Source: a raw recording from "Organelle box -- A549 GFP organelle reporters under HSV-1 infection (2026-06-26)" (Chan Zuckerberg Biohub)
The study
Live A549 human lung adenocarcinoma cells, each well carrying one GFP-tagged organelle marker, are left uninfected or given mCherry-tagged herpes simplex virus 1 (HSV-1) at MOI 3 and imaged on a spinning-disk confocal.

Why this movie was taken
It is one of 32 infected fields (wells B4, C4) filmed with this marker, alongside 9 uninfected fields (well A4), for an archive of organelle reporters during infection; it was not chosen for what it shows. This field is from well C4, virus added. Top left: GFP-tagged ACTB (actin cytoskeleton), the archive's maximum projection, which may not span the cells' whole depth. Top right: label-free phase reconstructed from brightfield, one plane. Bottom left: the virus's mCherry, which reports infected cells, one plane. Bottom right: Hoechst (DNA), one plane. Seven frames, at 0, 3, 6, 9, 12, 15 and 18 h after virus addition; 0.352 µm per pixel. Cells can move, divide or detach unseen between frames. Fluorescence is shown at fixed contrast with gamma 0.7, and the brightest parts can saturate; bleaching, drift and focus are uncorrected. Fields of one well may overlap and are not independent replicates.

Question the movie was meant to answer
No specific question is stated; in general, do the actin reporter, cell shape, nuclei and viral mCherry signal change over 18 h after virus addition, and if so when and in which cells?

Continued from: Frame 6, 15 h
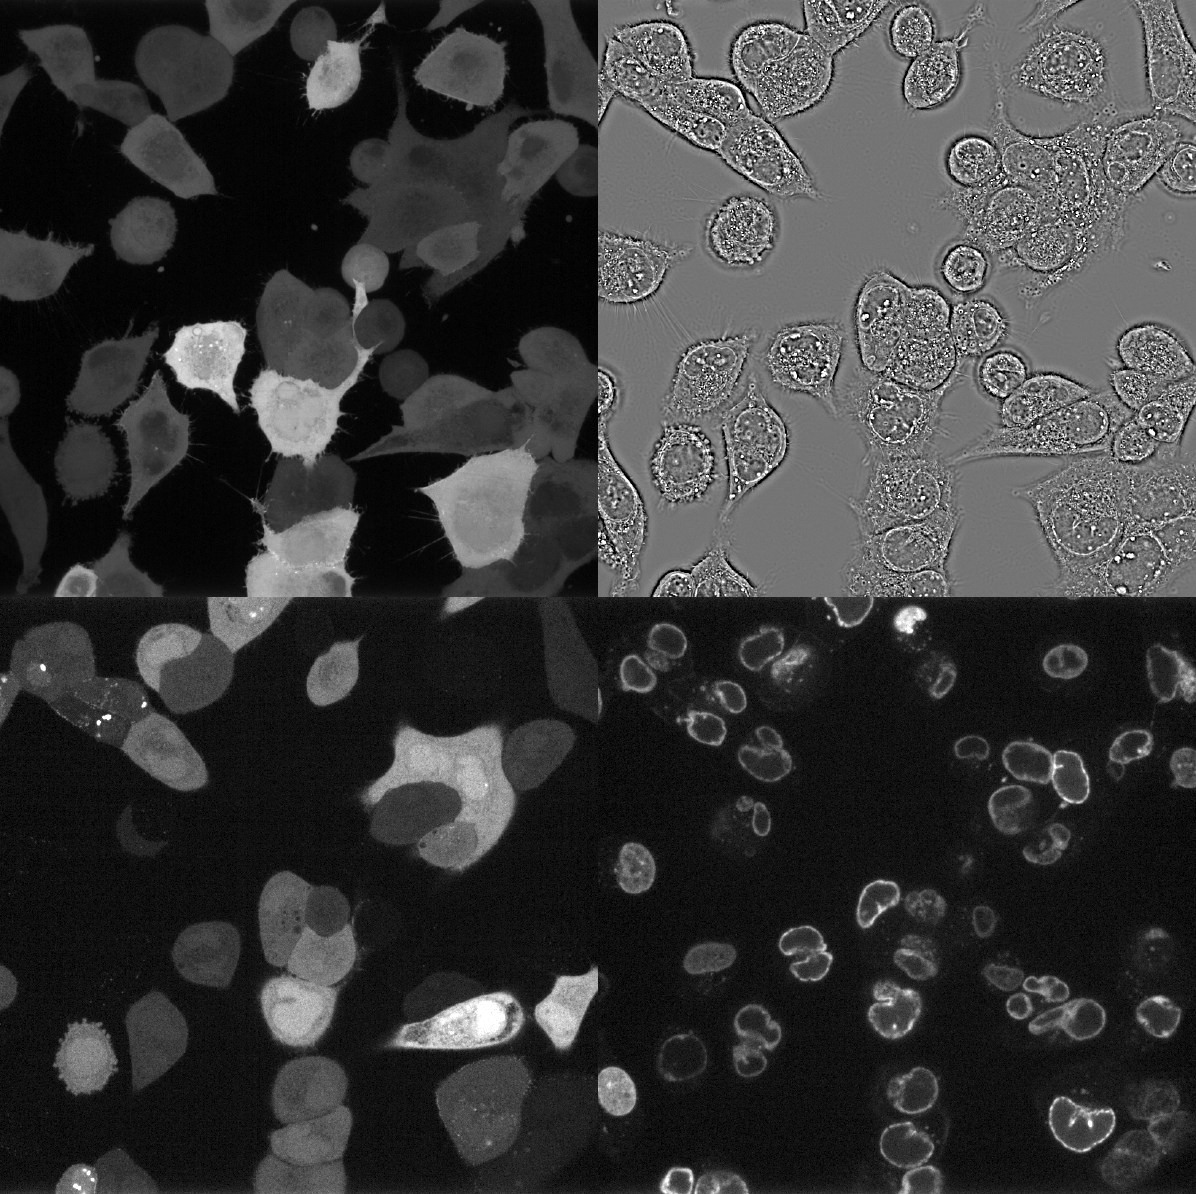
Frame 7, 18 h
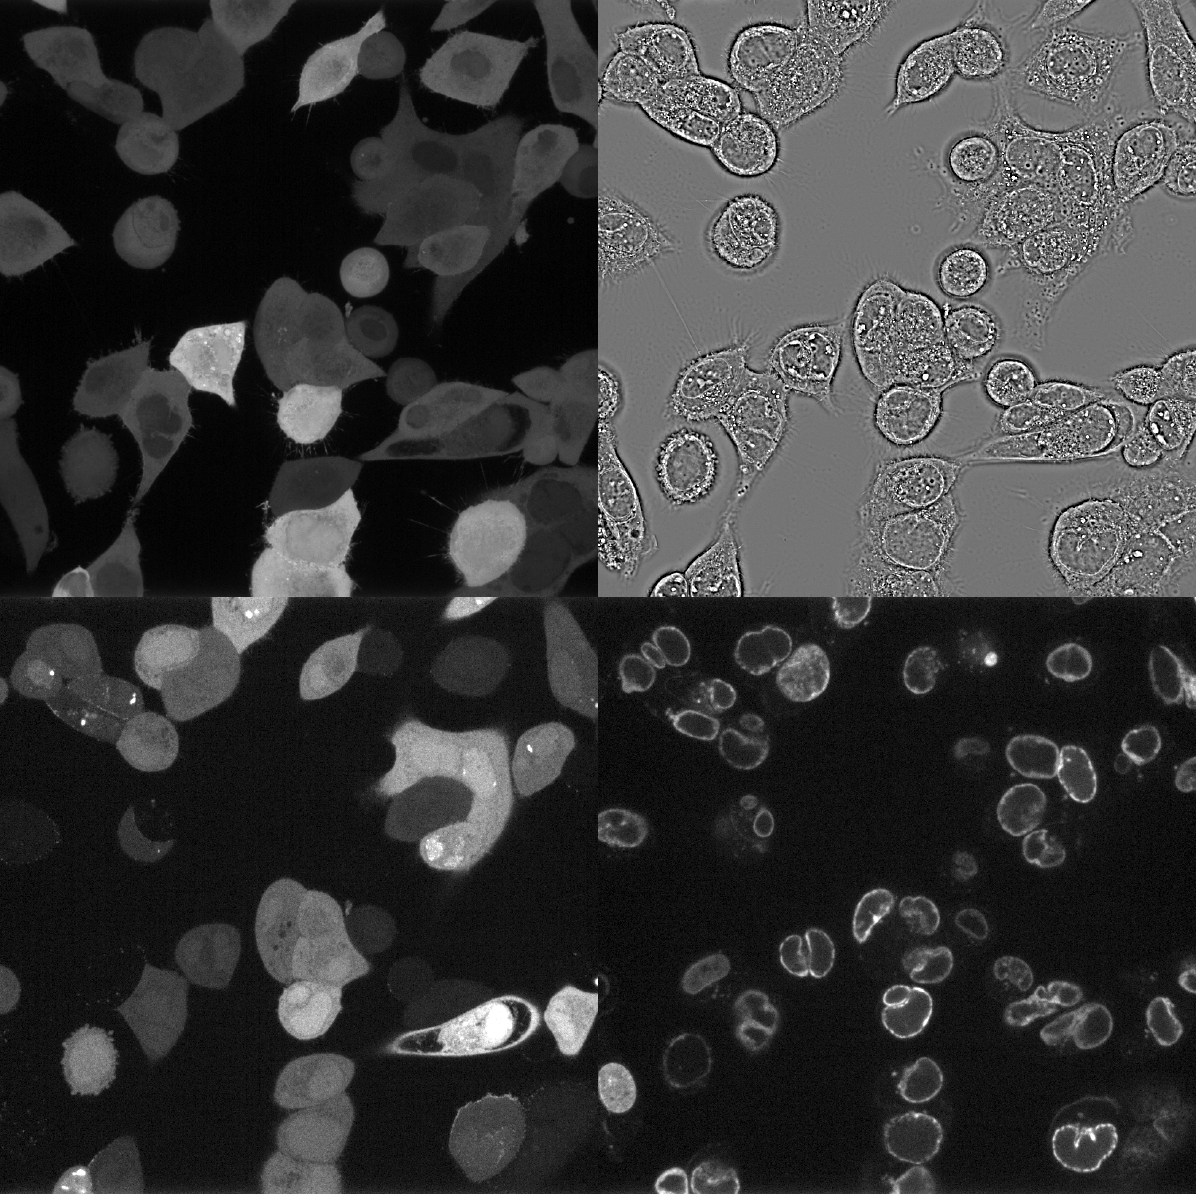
Infected cells are contracting again while viral expression still spreads. Three mCherry-positive cells that had re-spread are now compact: the very bright GFP-ACTB cell, which withdrew its long process, the large bright cell, and the upper-left spindle. The first two left radial actin fibres, so adhesions probably lasted longer than the cell edge. Late cytopathic rounding is plausible, but other positive cells remain spread and the spindle near the top has lengthened again.

The angular cell at the upper right, barely detectable at 15 h, and a spread left-edge cell are now faintly positive, with DNA at the rim in the first and partly so in the second, consistent with late starts. The smaller nested cell has reached the broad cell's mCherry level, with nuclear foci, yet stays distinct in GFP-ACTB.

In the elongated cell, the gaps have become a large cavity curving around its nucleus, lacking both reporters; it still retains mCherry, suggesting no gross rupture. The dying candidate shows only a small bright ball of DNA without division, which keeps death likelier than mitosis; since a spot of similar size was in focus at 12 h, the plane may simply cut the mass differently. It is still intact and is now faintly mCherry-positive, so viral protein has accumulated in it.

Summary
A549 cells use cortical actin, protrusions and adhesions to stay spread. HSV-1 is known to express its genes and replicate in the nucleus, displacing host chromatin as replication compartments expand (PMC6832731). At 0 h most cells were spread and mCherry-negative. A few contracted by 3 h, and most had rounded by 6 h, many leaving radial actin strands that were probably still anchored. mCherry was first detected at 6 h in a handful of cells, was widespread by 9 h, and kept rising and reaching late starters through 18 h. Nuclei with Hoechst at the rim around a dim interior rose from about 20% at 6 h to about two-thirds at 15–18 h. One broad cell probably fused with a neighbour by 6 h and held two nuclei from 9 h. From 9 h, several rounded cells re-spread while expressing mCherry, so their actin and adhesions could still rebuild. By 18 h three of these had contracted again, while other positive cells stayed spread. One elongated, strongly positive cell developed a large cavity, and one round cell carried condensed DNA, seen as a spot by 12 h and probably marking death. Most cells remained attached.

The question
Largely answered for timing. Actin organisation and shape change first (3–6 h), then partly reverse (9–15 h), with some renewed contraction at 18 h. mCherry appears at 6 h, is widespread at 9 h and rises unevenly to 18 h. DNA margination becomes common from 6–9 h, broadly accompanying mCherry, though not perfectly. In three uninfected fields of well A4 the cells instead kept spreading and dividing, with no mCherry; in the two where nuclei were measured, none had marginated DNA. Two other infected fields, from C4 and B4, repeated the early loss of spread area, later mCherry and margination. These changes are therefore tied to virus addition rather than to imaging or ordinary motility. Early rounding still precedes detectable mCherry and does not match it cell by cell, so incoming virus, unseen early expression or something else in the inoculum remain possible causes. One control well and three-hour gaps limit the conclusion.

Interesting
1. Nuclear exclusion of GFP-ACTB weakens in infected fields: median nuclear-to-cytoplasmic signal rises here from about 0.5 to 0.86, but stays near 0.5–0.6 in two uninfected fields. Actin might enter the nucleus, or cytoplasm above it might thicken in the projection; much of the rise accompanies rounding at 6 h. In one earlier study HSV-1 did not induce nuclear actin filaments in human fibroblasts, though reports conflict (PMC5850386). Moderate confidence in the change, low in its cause; measure nuclear GFP in z-stacks, with a free-GFP control.

2. Contraction, re-spreading and renewed contraction suggest separable early and late phases. The sequence is clear in a few cells, its cause uncertain. Compare mock-treated, UV-inactivated and replication-blocked virus at ten-minute intervals, with an adhesion marker.

3. Neighbouring cells meet two fates. The broad cell probably fused with one neighbour by 6 h: their twofold GFP-ACTB difference vanished, and two nuclei then shared one mCherry compartment. The HSV-1 proteins gB, gD and gH/gL suffice for cell–cell fusion (PMC10892784), but the fusion moment was not seen. Two other neighbours stayed separate, touching it from at least 9 h and turning on mCherry by 12 h at different levels; contact spread or delayed primary infection could explain this. Moderate confidence in fusion and delay, low in their causes. Add a membrane marker and z-stacks, neutralising antibody after entry, and a gE-deficient virus.

